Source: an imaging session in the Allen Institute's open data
# Inhibition in the visual cortex of a mouse that stops only briefly to drink

This mouse ran about 1.5 km during an hour of watching pictures, and it braked each time it earned a drop of water. At those moments, almost nine in ten inhibitory neurons in its upper visual cortex became less active. The cells that respond most to pictures recovered as soon as the mouse ran again. A larger and more superficial group, which is most active on a blank screen, stayed low for several seconds more, even though the mouse was by then sprinting.

The mouse also had a blind spot in its behaviour. It almost never reported one of the eight pictures, although that picture was among the strongest drivers of its inhibitory cells. Across the session, these cells gave a dependable account of what was on the screen and how the body was moving, and only a faint one of what the mouse would decide.

## The circuit and the experiment

Cortical inhibitory neurons, or interneurons, fall into a few families known from other work. Parvalbumin cells restrain the cell bodies of excitatory neurons, and somatostatin cells restrain their dendrites. VIP cells mainly inhibit other interneurons, especially somatostatin cells, which inhibit them in return. Layer 1, just under the surface, holds further types that act on the tips of dendrites. In visual cortex, VIP cells favour weak stimuli and somatostatin cells strong ones (Millman et al., 2020, eLife).

Here the calcium indicator jGCaMP8s was targeted to all of these families at once, in an adult female mouse. Eight planes of primary visual cortex, from 28 to 300 µm deep, were each imaged about 9.5 times a second. The recording does not reveal a cell's family, so the groups below are named for what they do.

A natural picture flashed for a quarter of a second every three quarters of a second, with grey in between. The mouse earned water by licking when the picture changed. The eight pictures were the familiar training set, and occasionally a flash was omitted. Five minutes of grey came before and after the task, and a repeated film came last. The mouse ran 85% of the time in the task, averaging 43 cm/s. It answered 139 of 186 changes in the first 43 minutes. Then it largely quit, answering 5 of 92, but kept running.

The focal planes drifted during the hour. Of 601 cell bodies, the 311 distinct cells that stayed reasonably in focus are described here. Signal sizes are percentages of a cell's baseline fluorescence, and ± gives a standard error.

## 1. Half the interneurons are most active when pictures go away

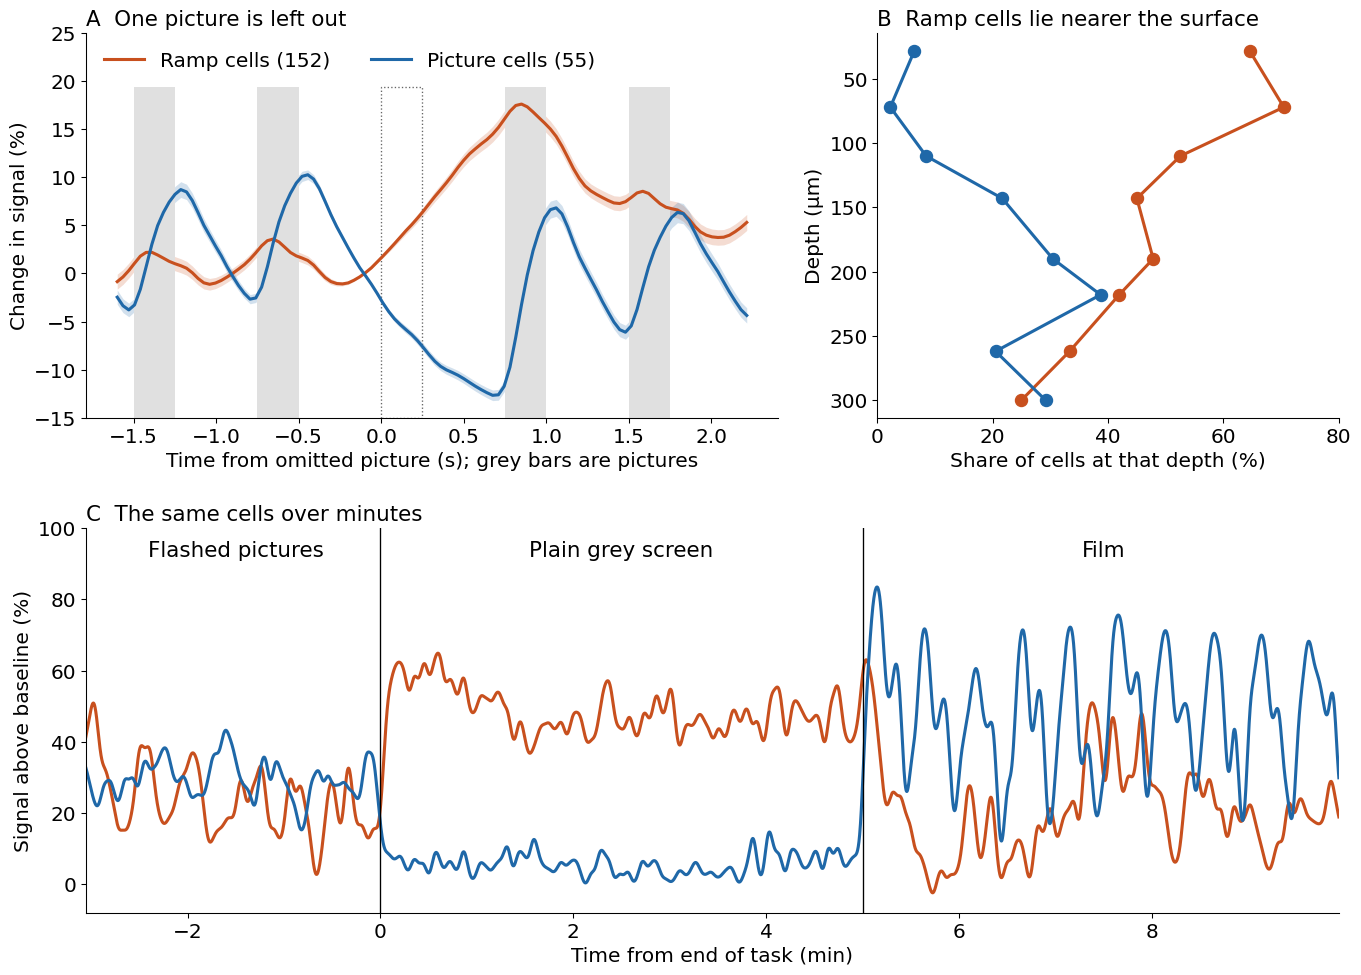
An omitted flash drove cells in opposite directions (panel A). In 152 cells (49%), called ramp cells here, activity climbed through the gap by 14% on average. In 55 cells (18%), called picture cells, it fell by 12%. The other 104 did neither reliably, and the two groups are the ends of a continuum. Each cell behaved nearly identically in separate halves of the omissions (correlation 0.95), and the split remained when running speed held steady.

The mixture changed with depth (panel B). In the top two planes, in and around layer 1, 68% of cells were ramp cells and only 4% were picture cells. Below 200 µm the shares were 34% and 29%.

The ramp did not wait for the picture to fail to appear. It began in ordinary gaps too, about a quarter of a second after one flash ended and as long before the next. The flash then cut it off: ramp cells peaked 0.09 s after picture onset, whereas picture cells peaked at 0.31 s.

When the flashes ended for good, ramp cells kept climbing for about 3.5 s and stayed high for five minutes (panel C). Comparing only periods of fast running, they stood at 22% late in the task, 52% on the grey screen and 22% during the film. Picture cells stood at 31%, 7% and 54%. The stronger a cell's ramp, the more it preferred grey to the film (rank correlation 0.75). The preference was less general before the task, when 100 of the 152 ramp cells favoured grey over flashes, compared with 137 afterwards.

The simplest reading is that pictures hold ramp cells down and an omission lets them recover. No signal of surprise is needed. VIP cells are known to ramp in this task (Garrett et al., 2020, eLife), and electrical recordings show visual cortical ramps passing smoothly through the moment of omission (Nitzan and Buzsáki, 2025, Science Advances). Ramp cells probably include VIP cells, and picture cells probably include somatostatin and parvalbumin cells. But 20 of the 31 cells at 28 µm also ramped, which suggests that the resident interneurons of layer 1 share the behaviour.

## 2. After a reward, ramp cells stay low while the mouse sprints

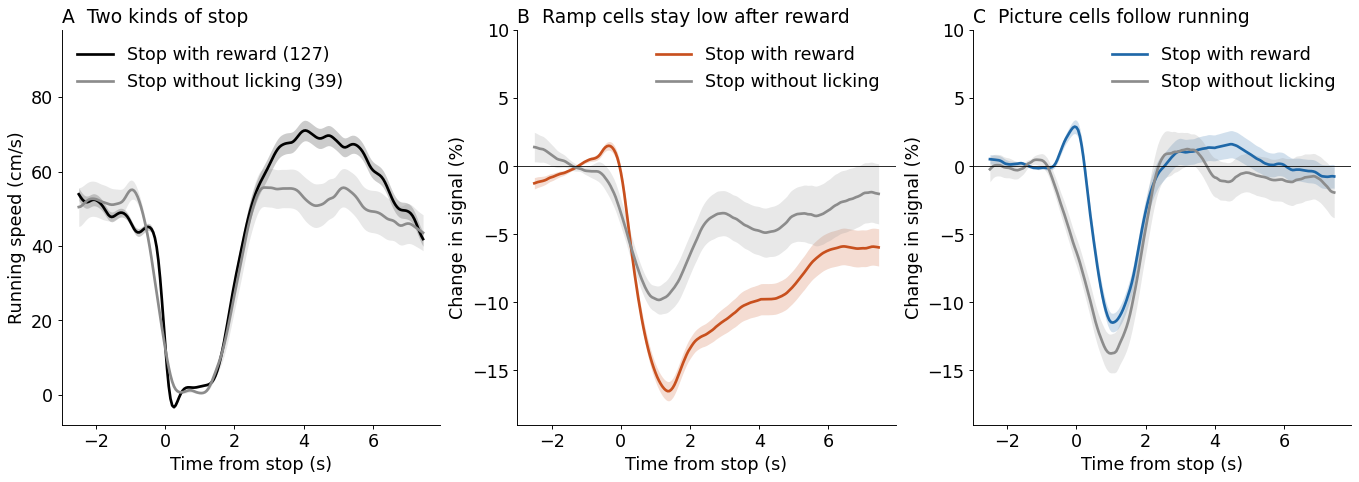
After a rewarded change the mouse stood almost still for about a second and a half. Between 0.75 and 2.25 s after the change, 270 of the 311 cells were less active than before, and only 6 were more active.

Most of this early fall goes with stopping. The mouse made 39 stops of similar length without licking (panel A). Picture cells fell by 12% at these stops and by 9% at rewarded ones, and they recovered promptly after both (panel C). This fits earlier work showing that running raises activity in all three main interneuron families during visual stimulation (Pakan et al., 2016, eLife).

Ramp cells did something more (panel B). They fell by 15% at rewarded stops, against 9% at the others, and they were slow to return. Four to six seconds after a rewarded change, the mouse was running at 64 cm/s, up from 43 cm/s beforehand. Yet ramp cells were still 9 ± 1% down, and 107 of the 152 were individually depressed. The deficit was the same on trials when licking had already ended, and it was absent after missed changes.

Stopping explains a third to a half of this late deficit, since ramp cells were 4 ± 2% down at the same delay after stops without licking. Most of those stops came after the mouse had quit, which makes them an imperfect comparison. However, a prediction from running, pictures and unrewarded licks throughout the task gave the same answer: a fall of 3 to 4%, against the 9% observed. The same prediction accounted well for the picture cells.

The direction is unexpected if many ramp cells are VIP cells. In mice first learning an auditory task, reward excited most VIP cells across the cortex, including visual cortex (Szadai et al., 2022, eLife). Here the reward was well practised and came with an abrupt halt. One guess is that ramp cells receive an arousal or readiness input, perhaps cholinergic, that relaxes after a drink. Relaxing would cost the mouse nothing, because changes never came less than 7.5 s apart. The session cannot separate water itself from sustained licking or from this pause in expectation.

## 3. The cells register a picture that the mouse ignores

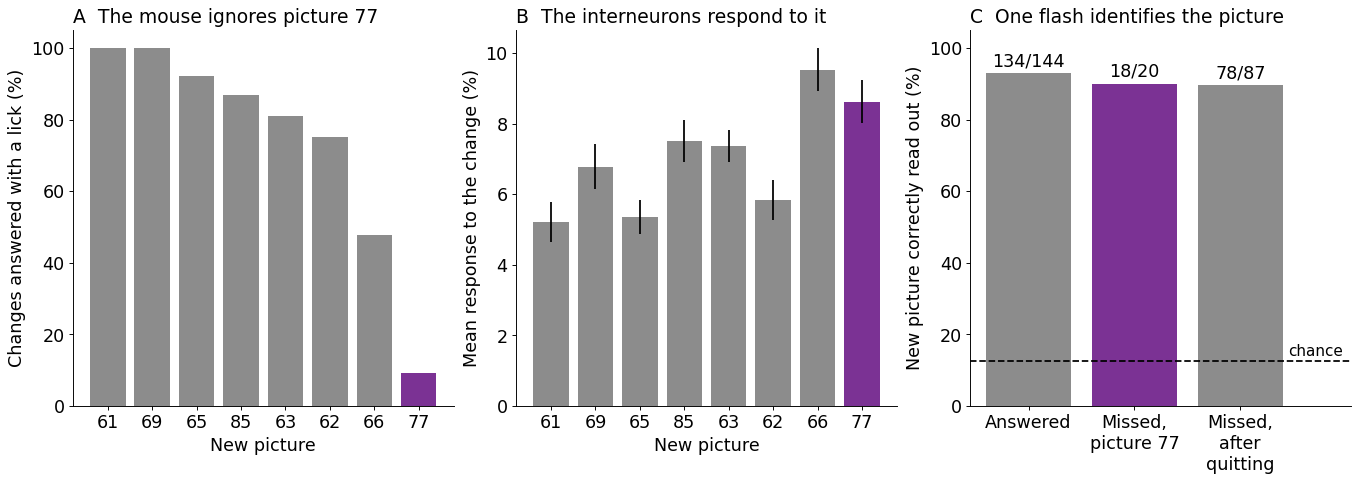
While it was still working, the mouse answered 126 of 141 changes to six of the pictures (89%). It answered 11 of 23 changes to picture 66 of the Allen set, and just 2 of 22 changes to picture 77 (panel A). The failure ran in one direction only. When picture 77 was replaced by something else, the mouse licked 19 times out of 22. Mistaken licks to repeats were also rarer for picture 77, at 3% of flashes against 9% for the others.

The interneurons had no such difficulty. Over the same period, changes to pictures 66 and 77 evoked the two largest mean responses, 9.5% and 8.6%, against 5.2 to 7.5% for the rest (panel B). A readout trained on other stretches of the session identified picture 77 from its first flash in 18 of the 20 missed changes. That matches its accuracy on answered changes, 134 of 144, where chance is one in eight (panel C). For a given picture, the early response was not reliably larger on answered than on missed changes, after allowing for misses coming later in the session, when all responses were smaller.

The information therefore reached this part of cortex. It is tempting to conclude that strong inhibition hid the picture from the excitatory cells, because pictures that drove the interneurons harder were answered less often (correlation −0.70). But this rests on eight pictures. With responses measured after the mouse had quit, it persisted for repeated flashes (−0.6) but not for changes (−0.09). Strong interneuron responses may also simply reflect strong excitation. An equally plausible guess is that circuits downstream had learned to treat this picture as a cue to keep running.

## 4. Each picture leaves a trace that outlasts the flash

Ramp cells did not treat all pictures alike. Between flashes of picture 61 they stood at 12%, and between flashes of picture 62 at 29%. That difference is as large as the whole omission ramp. Two pictures, 62 and 63, gave the highest level in 101 of the 152 ramp cells. Across the population, 302 of 311 cells had a between-flash level that depended on the picture, after allowing for running speed.

The grey gaps were thus full of information. The calcium signal in the last fifth of a second before a repeat identified the current picture 99.7% of the time. At the end of an omission, more than a second after any picture had been visible, it still did so 90% of the time.

The two groups updated at different speeds. After a change that the mouse let pass, picture cells reached half of their new pattern in 0.3 s and lost half of the old one in about 0.75 s. Ramp cells took about 1.6 and 1.8 s.

This need not be a memory held in spiking. Calcium clears slowly, at rates that can differ between cell types, and would by itself smear brief responses across the gaps. Firing inferred from the calcium, a noisier measure, identified the picture in 74% of ordinary gaps and at the end of 35% of omissions. The picture-specific levels do argue against a simple seesaw between the groups. The pictures that most excited the picture cells were not those that most lowered the ramp cells (correlation 0.08 over eight pictures). Ramp cells probably receive their own picture-selective mixture of excitation and inhibition.

## 5. Responses shrink within a second and over half an hour

A new picture raised the average cell by 6.7%, and a well-repeated one by 3.4%. In all, 168 cells responded reliably more to a change than to a repeat of the same picture, and almost none responded reliably less. The drop was complete by the second flash, even when the mouse did not lick. After an omitted flash, picture cells rose by 16% against the usual 8%, but mostly because they started lower, and they peaked no higher than usual. Allowing for calcium left over from earlier flashes, the pause strengthened their response by about a quarter, somewhat less than a new picture did. Such quick loss and partial recovery would fit depression of the excitatory synapses that feed them.

A slower decline ran alongside. The mean response to repeats fell from 4.8% in the first ten minutes to 2.9% between minutes 30 and 40, and then stayed there. It fell equally in the 116 cells with the steadiest focus, and it did not recover when the mouse ran faster late in the hour. Picture cells lost only about a quarter of their response. Ramp cells lost more than half of theirs, while their omission ramp grew from 9% in the first ten minutes to 15% over the next thirty. Part of the decline may therefore come from pictures holding ramp cells down more firmly. Habituation or waning arousal could explain the rest, and some contribution from drift remains possible.

Quitting changed the cells far less than it changed behaviour. The mouse answered 32 of 48 changes in the ten minutes before it quit and 1 of 55 in the ten minutes after. The interneurons' response to a change went from 6.2% to 5.7%, each ± 0.5. The mouse also sped up, from 31 to 50 cm/s, and for the same picture and speed the fall was somewhat larger, at one to two percentage points. After quitting, the cells still identified the new picture in 78 of 87 missed changes. The mouse thus stopped working, presumably from satiety after about a millilitre of water, while its visual cortex went on registering the changes.

## 6. A long gap makes the mouse lick, and ramp cells weakly foretell it

The working mouse rarely licked during an omission itself (8%, against 9% for an ordinary repeat). But it licked at 44% of the flashes that followed an omission, although the picture had not changed. Those flashes drive a steeper rise in picture cells, as a new picture does, so they may resemble a change to the rest of the brain.

Ramp cells were more active at the end of the gap when such a lick was coming. For a given picture the difference was 9 ± 2%, over 84 omissions. It shrank to 6 ± 3% after allowing for running, time since reward and similar factors. Picture cells showed no such difference. Ramp-cell activity also failed to predict ordinary false alarms, or whether a true change would be answered. The link is therefore tentative. Ramp cells may share an input with the mouse's growing readiness to lick without causing the lick.

## 7. A few cells mark the start of an action

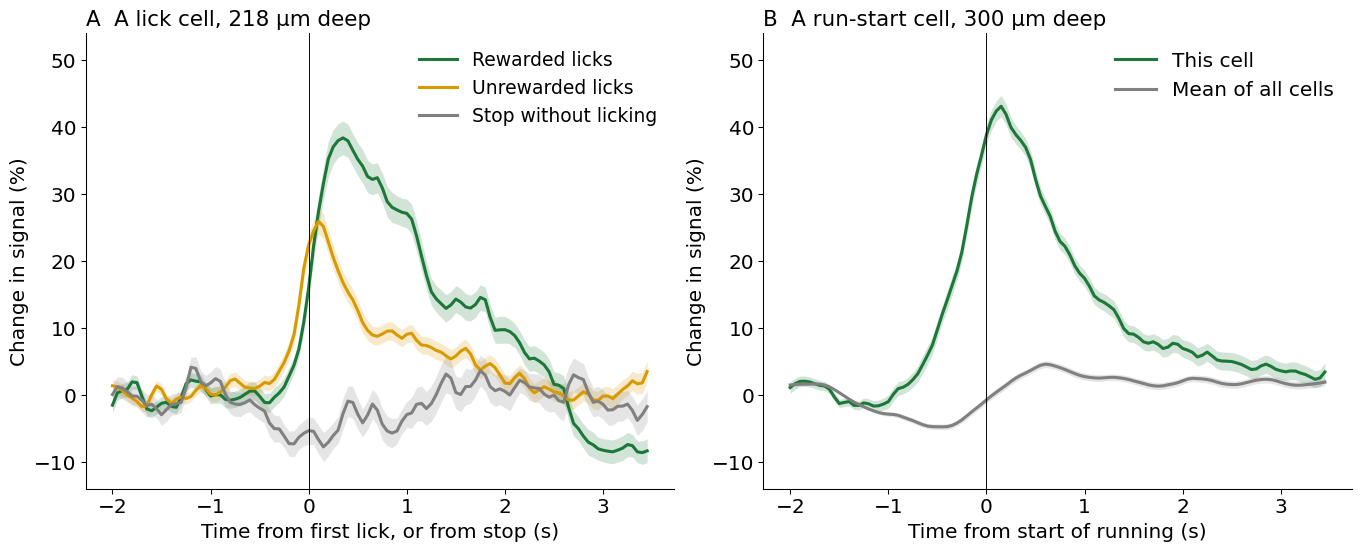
Seven cells, between 110 and 300 µm deep, clearly rose at the start of licking while most of their neighbours fell. They averaged 17% for rewarded bouts and 9% for unrewarded ones. They also rose during the few spontaneous bouts outside the task, and as a group they fell when the mouse stopped without licking. The strongest peaked at 38% for rewarded licking and 26% for unrewarded licking (panel A). In the unrewarded bouts, its rise began about 0.2 s before the tongue touched the spout.

Another cell, at 300 µm, marked the opposite transition (panel B). Over 324 starts of running it began to rise at least half a second before the wheel picked up speed, and it peaked at 43% about 0.15 s after. It had lost half of that by 0.8 s, while the mouse ran on. It behaved the same way when no licking was involved.

The brain did shift slightly with licking, but the estimated shift was far too small to explain the lick cells. They also brightened, by 3 to 4%, before the dimming glow of the surrounding tissue was subtracted. Input from motor or neuromodulatory centres is a likely source for both kinds of signal. An average over the population would hide them entirely.

## How far this reaches

These results come from one patch of cortex in one mouse on one day. Neither the pupil nor the excitatory cells were measured in the data used here, so arousal and the effect of inhibition on cortical output are inferred. The main divisions held when all 601 cell bodies were included. They also survived full subtraction of the glow from surrounding tissue, which left 139 ramp cells and all 55 picture cells. Within those limits, the interneurons here range between two kinds of behaviour. One, found mostly in the deeper planes, follows pictures and running from moment to moment. The other, which dominates near the surface, is held down by pictures, rises in their absence, and is slow to return after the mouse has been paid.

